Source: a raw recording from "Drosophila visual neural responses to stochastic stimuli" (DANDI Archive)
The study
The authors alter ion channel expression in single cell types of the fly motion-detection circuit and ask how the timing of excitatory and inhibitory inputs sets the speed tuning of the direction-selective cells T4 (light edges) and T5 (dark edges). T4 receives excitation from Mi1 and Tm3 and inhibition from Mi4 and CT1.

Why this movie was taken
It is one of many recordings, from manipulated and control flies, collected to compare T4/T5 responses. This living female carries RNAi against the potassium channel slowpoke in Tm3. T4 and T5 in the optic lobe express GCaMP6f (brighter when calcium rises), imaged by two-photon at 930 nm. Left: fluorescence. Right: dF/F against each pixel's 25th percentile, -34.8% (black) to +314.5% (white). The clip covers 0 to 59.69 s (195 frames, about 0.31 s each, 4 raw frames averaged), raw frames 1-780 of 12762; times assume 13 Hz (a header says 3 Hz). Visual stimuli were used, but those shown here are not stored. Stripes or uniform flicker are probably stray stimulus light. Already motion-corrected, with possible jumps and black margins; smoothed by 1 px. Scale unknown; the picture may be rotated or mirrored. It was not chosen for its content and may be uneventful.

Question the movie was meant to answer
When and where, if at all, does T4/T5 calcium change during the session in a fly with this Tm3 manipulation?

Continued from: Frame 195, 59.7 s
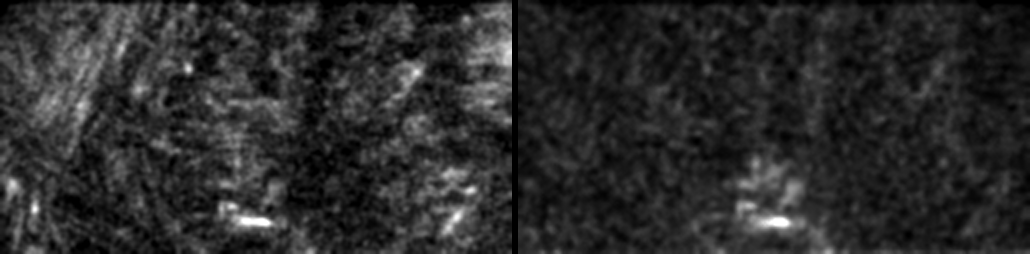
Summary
T4 and T5 compute motion direction by comparing inputs from neighbouring points in space. In T4, Mi1 and Tm3 excite while Mi4 and CT1 inhibit; losing slowpoke, a potassium channel that helps membranes repolarise, could alter Tm3's signals. GCaMP6f shows T4/T5 arbors near rest for most of this minute, with three strong waves of activity.

The first entered at one edge of the field at 11.4 s, passed through adjacent processes and left at the opposite edge by about 14 s. The second entered there at 32.9 s and ran the other way in a neighbouring band, leaving by 35.1 s. The third began at 59.4 s where the first had, and was repeating its path at 59.7 s. Each came as the background light rose, probably stray light from a brightening display. Weak, brief responses at 23.7 and 45.5 s came as it fell. Edge spots at 28.9–29.8, 37.2 and 46.5–46.8 s are more likely tissue slips.

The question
The movie largely answers when and where. Calcium rises at 11.4–13.8, 32.9–35.1 and 59.4–59.7 s, and weakly at 23.7 and 45.5 s, in small groups between the two dense neuropils, probably in lobula plate layers. Movement does not explain the waves: the tissue was almost in register for most of them, and the slip at 36.3 s gave no cluster. Only 13.2 s combines activity with a large displacement. An unmanipulated CT1-driver fly and a second slowpoke-RNAi fly have strong waves starting within about 0.3 s of the first two, so these are probably visual responses. The stimulus itself is not stored, T4 and T5 are not separated, a constant change in resting calcium would be hidden, and the effect of slowpoke loss on speed tuning is not shown.

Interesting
1. The wave reverses, and the two directions use parallel bands with almost no overlap; another fly of this genotype shows the same. The bands are probably lobula plate layers with opposite preferred directions. Confidence is fairly high for the reversal, moderate for the layers. Confirm with the stimulus log and layer-specific T4/T5 drivers.

2. Responses while the light falls are much weaker than those while it rises. T5 may be poorly sampled in this plane, or the dark edge less effective; the CT1-driver fly responds strongly to both. A Tm3 effect should weaken T4 first, so this is not an obvious slowpoke effect. Confidence is low. Compare T4-only and T5-only flies of both genotypes.

3. Thin neurites beside the active arbors light in step with each wave. They may be axons of successive cells, so axon and terminal timing could be compared in one plane. Confidence is moderate, because the brief displacement at 13.2 s could expose some. Trace them in a structural stack with a calcium-insensitive red marker.

